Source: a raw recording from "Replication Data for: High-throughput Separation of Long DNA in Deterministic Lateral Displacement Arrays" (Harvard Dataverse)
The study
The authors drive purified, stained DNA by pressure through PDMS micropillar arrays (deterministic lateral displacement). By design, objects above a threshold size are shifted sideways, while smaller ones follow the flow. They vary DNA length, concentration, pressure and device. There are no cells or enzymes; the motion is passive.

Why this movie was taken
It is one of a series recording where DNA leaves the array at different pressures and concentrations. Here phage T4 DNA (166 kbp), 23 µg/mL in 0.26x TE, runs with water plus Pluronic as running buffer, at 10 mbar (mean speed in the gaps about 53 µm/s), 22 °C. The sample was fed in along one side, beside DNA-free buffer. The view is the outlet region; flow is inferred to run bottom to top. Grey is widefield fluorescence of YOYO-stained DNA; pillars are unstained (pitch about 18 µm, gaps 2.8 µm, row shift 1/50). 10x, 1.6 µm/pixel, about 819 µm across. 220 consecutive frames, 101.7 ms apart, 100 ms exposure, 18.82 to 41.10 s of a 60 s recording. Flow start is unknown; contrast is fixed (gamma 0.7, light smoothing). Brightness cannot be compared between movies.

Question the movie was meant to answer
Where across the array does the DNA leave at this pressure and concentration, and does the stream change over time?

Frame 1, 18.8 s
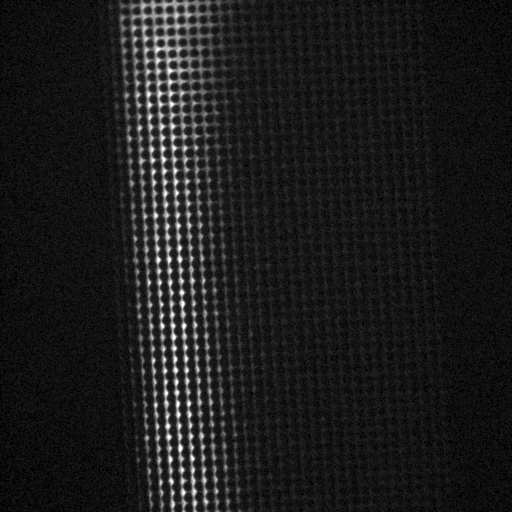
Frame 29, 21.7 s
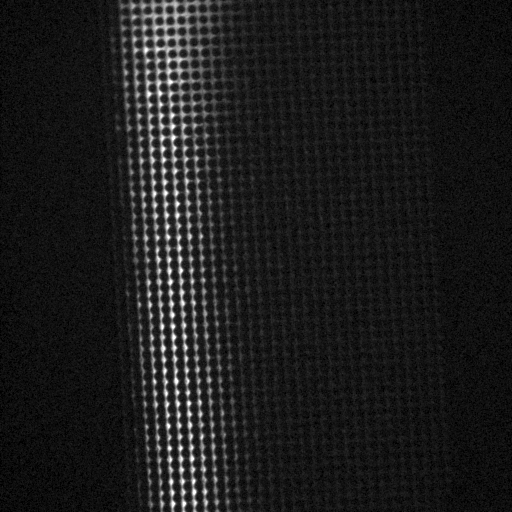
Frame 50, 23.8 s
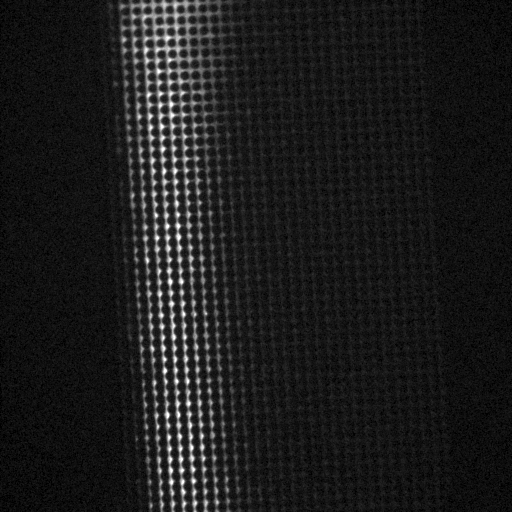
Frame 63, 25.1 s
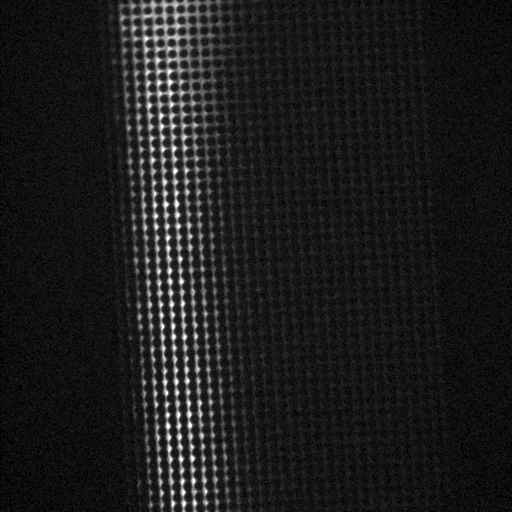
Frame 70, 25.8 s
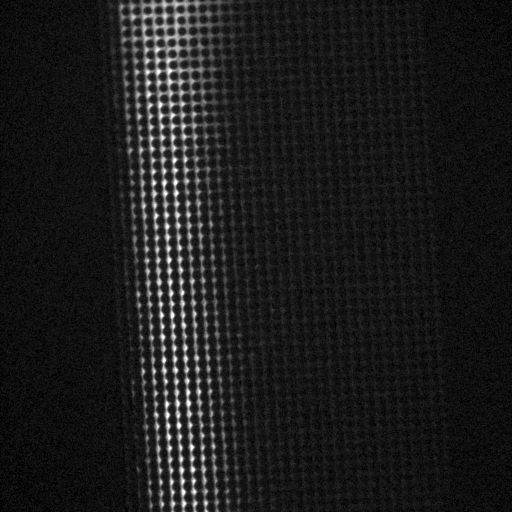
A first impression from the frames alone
T4 DNA fills the spaces between successive pillars only near the outlet, while it slows enough to balance the extra storage. Seen: upstream, DNA keeps to the lanes. Downstream it also occupies the lateral gaps, behind an oblique border that stays put for 22 s while parcels stream through. The notes measured a third to a half more signal per row there, gained mainly on the inner side, and parcel speed falling from about 37 to 25-28 µm/s. Slower transport plus more DNA per row keeps flux roughly constant, which defocus or uneven illumination alone would not produce. Inference: candidates are (a) a taller channel or wider gaps near the outlet, which would give more signal and less speed without any DNA physics; (b) cross-flow as fluid redistributes near the array's end, carrying DNA through lateral gaps; (c) crowded coils relaxing and entering slow pockets once shear drops; (d) DNA held in pockets or on PDMS from earlier runs. The inner-side bias and oblique border suggest cross-flow or a tilted geometric change. If sorting is read here, the exit position may partly reflect an end effect.

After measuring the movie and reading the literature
DNA slips sideways between pillars in one stretch
In a micropillar DNA sorter, concentrated DNA keeps to its lanes over most of the view but also fills the spaces between successive pillars in the last 15 to 20 visible rows, where it seems to be carried sideways towards the undisplaced side; what drives this is not settled.

The tests that decide the cause are missing or went against my first account. No movie shows the array end, a dye or beads. A network of equal gaps with stepped side walls, which I had favoured, fails in the main movie: it predicts more cross-flow at the visible bottom step than at the top, and about half the measured shift (0.23 against 0.43 lane).

What is seen is solid. A DLD array should keep long DNA in its lane while fluid slips between pillars. Over most of the stream the gap between successive pillars is almost empty (0.01-0.04 of the open space); in the top rows it fills to 0.3-0.55, further upstream on the inner side, in 220 of 220 single frames. Neither time averaging, the fixed display curve nor the 22 s excerpt produced it; the excerpt does hide whether it changes later. Signal per row rises 41%, largest inward, against 7% in DNA-poor columns of the same rows. The slowing is only 12-20%, not to 25-28 um/s, and flux balance is approximate.

Direction is the new measurement. On average the gap repeats the outer lane 0.4-0.5 s later and does not lag the inner lane. Per cell it is modest: 46 of 54 lean that way, 13 of 54 beyond their own null, against 63 of 90 and 8 of 90 mid-field. With the inward shift this favours sideways transport over stuck or diffusing DNA, but passage from lane to lane was not resolved.

Top filling recurs in 3 of 3 movies at 23 ug/mL. At 2.3 ug/mL and 100 mbar, filling instead peaks around a visible one-pillar wall step (variance ratio 0.04 to 0.34), with outer-lane lead in 59 of 72 cells, 34 beyond null. At 20 mbar it is weak and directionless (33 of 72, 0). The directional sign is thus clean in 2 of 5 movies. The lag at 100 mbar, 0.2 s, is too long for 12-fold faster flow, so brief trapping may contribute.

So 'near the outlet' should read 'near the top of the view'. Cross-flow is the best reading; whether the array end, wall steps or the polymer's own response drives it is open.

In the parts read, the source paper does not report this. That boundaries change DLD critical size and add lateral flow is in print (PMC11506467; PMC10603618), and lane width is known to follow local velocity ratios (PMC6110767). This is a new case of a known kind, useful as a caution: exit position may shift by about half a lane along one array.

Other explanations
1. Array end or outlet redistribution. FOR: top far stronger than the bottom wall step; model failure for the step. AGAINST: end not visible; filling also occurs at a mid-field step in 1 of 2 dilute movies. About 40% as the source.
2. Wall step. FOR and AGAINST as above. About 30% as the source.
3. Viscoelastic or crowding change (C/C* 8.8), with history so that DNA behaves differently before and after a step. FOR: would explain the weak bottom echo; top filling is 3 of 3 at 23 ug/mL and 1 of 2 at 2.3. AGAINST as sole cause: occurs in a dilute movie, steady for 22 s. Sole cause 10%, modifier 35%. Buffer differs too, so concentration is not isolated.
4. Taller channel or wider gaps. AGAINST: far-right columns gain only 7%; no one-sided lag expected. About 6%.
5. Pockets filling slowly from one neighbouring lane (trapping), without net through-flow. FOR: no lane-to-lane passage was resolved; the 0.2 s lag at 100 mbar does not scale with speed. AGAINST: inward centroid shift. About 12%.
6. Focus, tilt, illumination. AGAINST: far-right columns nearly unchanged; the border follows the stream's inner edge at 1000 mbar; blur gives zero lag on both sides. About 2%.
7. Stuck DNA. AGAINST: gap signal fluctuates with the outer lane. About 1%.

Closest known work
Nearest opened: PMC11506467, which states that DLD boundaries alter the critical size, including at the array centre, and degrade displacement. Same: wall-induced loss of uniform sorting. Differs: cells and simulation, no row-by-row map, no DNA.
PMC6110767 (opened): in a sieve-based DLD system the flow-lane width depends on local velocity ratio and varies along the device with outflow. Differs in scale, geometry, particles.
PMC10603618 (opened), same lab: says array geometry and boundaries may introduce a lateral flow component, and dead zones form upstream of pillars. Differs: waves in non-sorting arrays.
PMC10893274 (opened), same lab: DNA depletion zones and dead-zone washing. Differs: semidilute lambda DNA, non-sorting arrays.
PMC5827740 (abstract and opening only): viscoelastic medium shifts DLD critical size by about 40%.
What is left as new: only the row-by-row picture that gap-filling by long DNA switches on within one nominally uniform array; the cause is not established.

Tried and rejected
Focus, illumination, height: argued against by far-right columns and one-sided lag. Convergence to the array centre: rejected, since at 1000 mbar a stream right of centre also gains most on its right side. Lane-to-lane jumps in two dimensions: no clear off-lane peak, so only lane-to-gap transport is shown. Wall-step network as a full account of the main movie: fails on size (0.23 against 0.43 lane) and on where it should be strongest. Direction at 23 ug/mL, 100 mbar: outer-lane lean is 44 of 54 in the top rows but also 69 of 90 mid-field, so not specific; at 1000 mbar 38 of 54 and 54 of 90, same; flow exceeds the frame rate in both. Direction at 20 mbar dilute: none.

